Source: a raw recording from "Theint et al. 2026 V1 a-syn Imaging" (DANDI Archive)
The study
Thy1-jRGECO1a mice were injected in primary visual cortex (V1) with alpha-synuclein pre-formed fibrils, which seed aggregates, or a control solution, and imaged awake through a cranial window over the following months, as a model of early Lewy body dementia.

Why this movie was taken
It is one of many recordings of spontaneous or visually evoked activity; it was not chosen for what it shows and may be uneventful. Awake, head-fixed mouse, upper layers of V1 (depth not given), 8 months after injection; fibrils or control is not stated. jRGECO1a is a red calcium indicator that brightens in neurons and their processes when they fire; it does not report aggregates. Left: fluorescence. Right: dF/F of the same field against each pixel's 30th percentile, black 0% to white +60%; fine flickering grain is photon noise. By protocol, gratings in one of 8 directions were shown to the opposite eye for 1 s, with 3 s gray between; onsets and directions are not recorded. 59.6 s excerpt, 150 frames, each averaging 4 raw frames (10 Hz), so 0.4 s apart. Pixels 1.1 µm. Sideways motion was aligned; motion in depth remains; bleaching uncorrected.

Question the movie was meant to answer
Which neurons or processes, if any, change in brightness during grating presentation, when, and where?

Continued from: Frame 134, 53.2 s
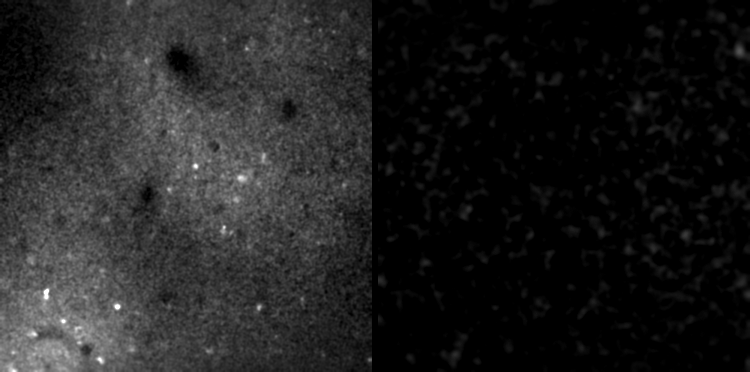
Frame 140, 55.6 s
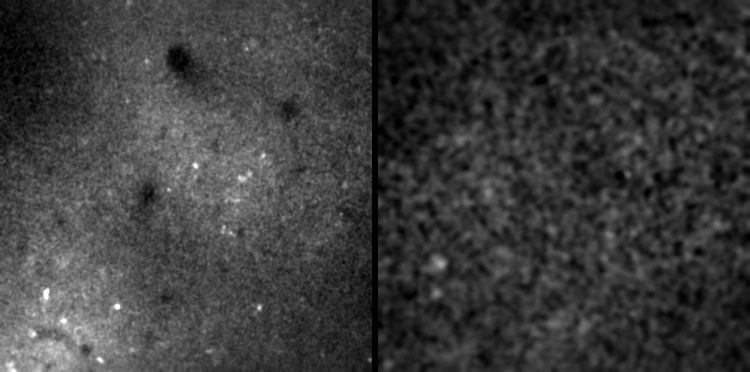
Many axons and dendrites probably become active together at the end of this interval, after a quiet stretch. The neuropil recovers only weakly on the right at 53.6 s, falls to almost uniform black by 54.4 s and barely lifts at 54.8 s. It then brightens across nearly the whole field at 55.2 s and stays raised at 55.6 s, most evenly filling in on the left. The persistent bright spots keep their contrast in the dark and the bright frames alike, and the small gap above the central cluster is still visible at 55.2 s, so shared calcium entry explains the rise better than a new focal plane. The gap is less distinct at 55.6 s, so a slight shift may follow.

Two compact structures above the lower bright patch, near the left margin, stand out only at 55.6 s, the upper one stronger. They lie about 60 µm from the pair active at 52.0 s, so they are probably other cells or processes. The upper-right margin structure is raised again at 55.2 s and weaker at 55.6 s.

The rise fits the roughly 4 s series, though arousal or movement triggered by the stimulus remains possible.

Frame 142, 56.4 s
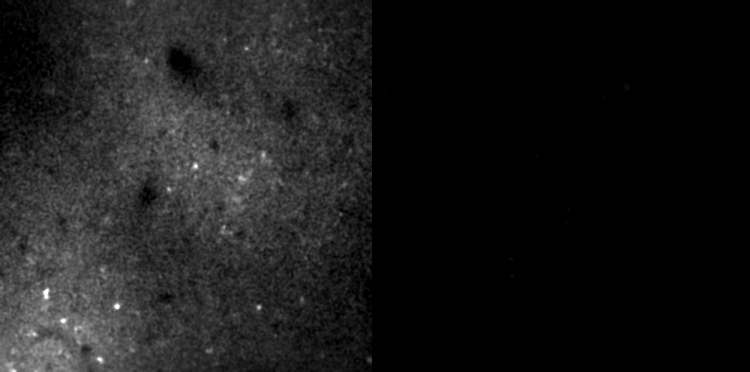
The broad neuropil activity ends here, and calcium leaving many processes at once probably causes the collapse. Axons and dendrites stay raised at 56.0 s, dimming somewhat on the lower right while a faint band persists left of the central cluster. By 56.4 s the whole field is about 10% below its low level. With a half-decay of 0.11 to 0.18 s in V1 neurons of Thy1-jRGECO1a mice (PMC6181368), an interval of 0.4 s is long enough for most of a transient to clear, and the undershoot suggests that ongoing activity is briefly suppressed as well. The persistent spots keep their contrast at 56.0 and 56.4 s, which argues against a large depth shift, although the small gap above the central cluster grows clearer and a slight one is possible.

Of the two structures near the left margin, the upper, stronger one is nearly lost by 56.0 s while the lower stays raised. Their different decays suggest two separate cells or processes.

The elevation lasted about 1.2 s, like the first episode, and this fall fits the 4 s series. That keeps both grating-driven input and arousal triggered by the stimulus plausible.

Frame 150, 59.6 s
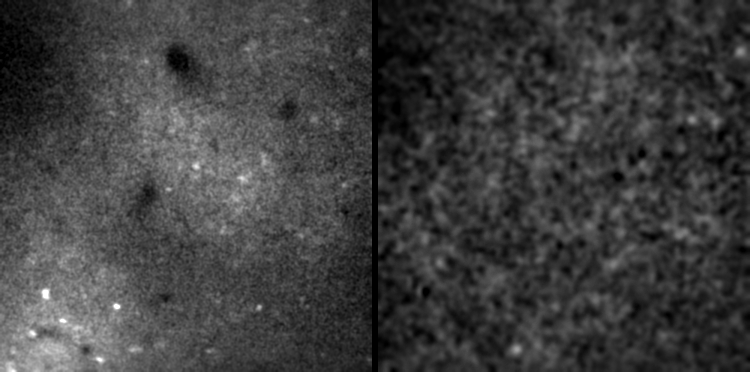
A scattered set of small neuronal structures probably fires one after another while the neuropil swings and recovers, ending with many axons and dendrites active together. The neuropil jumps to about 11% above its low level for a single frame at 57.2 s, drops again at 57.6 s, and is moderately raised from 58.0 s. The bright spots stay sharp throughout the jump and drop, so both are probably real and fall outside the 4 s series.

A compact spot between the upper vessel and the smaller gap is raised at 58.0 and 58.4 s, when one just below the upper vessel, active several times before, also brightens. Beside the smaller gap, a structure nearly doubles in brightness at 58.8 s, also in raw fluorescence, is weaker at 59.2 s and gone by 59.6 s, the rise and decay expected of a jRGECO1a transient in one cell or dendrite.

The upper-right margin structure is raised at 59.2 and 59.6 s as the neuropil brightens broadly. A spot near the bottom edge at 59.6 s lies about 25 µm from the one bright at 37.2 s, so it is probably a different structure. The final rise follows the one at 55.2 to 55.6 s by about 4 s. The recording thus ends with a trial-like rhythm in the neuropil and several recurrent candidates, but no proven grating response.

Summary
The tissue is upper-layer V1, where Thy1-driven jRGECO1a reports calcium entering excitatory neurons, their dendrites and axons when they fire or receive input. The neuropil rose and fell across most of the field, from about 24% above its low level (3.2 s) to 11% below it (48.4 s). The clearest rises came at 2.8–3.6, 7.2, 14.8–15.6, 23.2–24.0, 27.6, 35.6, 37.2, 45.2, 50.8, 55.2–56.0, 57.2 and 59.6 s. A 4 s cycle accounts for about a third of this variation, far more than chance, with a crest followed within a second by a trough (4.4, 8.8, 12.4, 40.4, 44.4, 48.4, 56.4 s). Swings at 6.4, 26.4, 37.2–38.0, 46.8 and 57.2 s fall outside it. Persistent bright spots, which act as focus markers, kept their contrast through nearly all the falls, and jRGECO1a in Thy1 mice halves within 0.2 s (PMC6181368), so most falls are probably real calcium changes. Those spots blurred clearly only at 3.2–3.6, 14.8–16.0, 36.8–38.4 and 50.8 s, where movement in depth probably contributed.

Small somata or dendrites brightened separately: near the bottom edge (repeatedly to 14.0 s, strongest at 37.2 s), right of the central cluster (7.2, 10.0–11.2, 13.6–14.4, 46.0, 49.6 s), a ring-shaped soma near the top edge (6.0, 14.4, 46.0–46.8 s), and at the upper-right margin (19.6–20.8, 27.6–28.8, 38.8, 51.6–53.2, weakly 59.2–59.6 s). The spots at 28.0 and 38.0 s near the cluster are different structures.

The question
The movie answers this partly. The neuropil as a whole follows the 4 s trial period, and another grating recording from this mouse shows the same rhythm, while one in darkness shows none clearly. Trial-linked drive is therefore likely, although arousal or movement triggered by the stimulus could share the rhythm. Monitor light leaking in is unlikely, because the change scales with tissue brightness. Among single structures, the best candidates are the upper-right margin one, whose onsets at 19.6, 27.6, 51.6 and 59.2 s are close to multiples of 4 s apart and coincide with the neuropil crest (38.8 s does not fit), and, less surely, the top-edge soma, which fires in one part of the cycle. Neither can be tied to a direction, because onsets and directions are missing.

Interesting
1. Four separated structures (bottom edge, two in the lower right, one left of and below the upper vessel) repeatedly brightened together, clearest at 2.8–3.2, 37.2 and 50.4 s, without a 4 s rhythm. They may be a co-active ensemble driven spontaneously or by behaviour. Confidence is moderate: focus slipped at or just after these events, but the association survives without the blurred frames. Running and pupil records with volumetric imaging would test it.

2. The neuropil often dips below its low level right after a crest while bright spots stay sharp. This could be brief suppression after a grating or a bout of arousal. Confidence is low to moderate, since a small shift or a vascular change could add to it. Aligning to stimulus logs, with a calcium-insensitive fluorophore, would help.

3. Several persistent central spots dim progressively, most abruptly near 15 s, while some in the lower patch brighten, and none follow the neuropil. They may be lysosomal indicator deposits, known in these mice (PMC6181368), with slow tilt or drift of the tissue. I am fairly sure they are not reporting firing, less sure what they are. Z-stacks and LAMP1 staining would identify them.

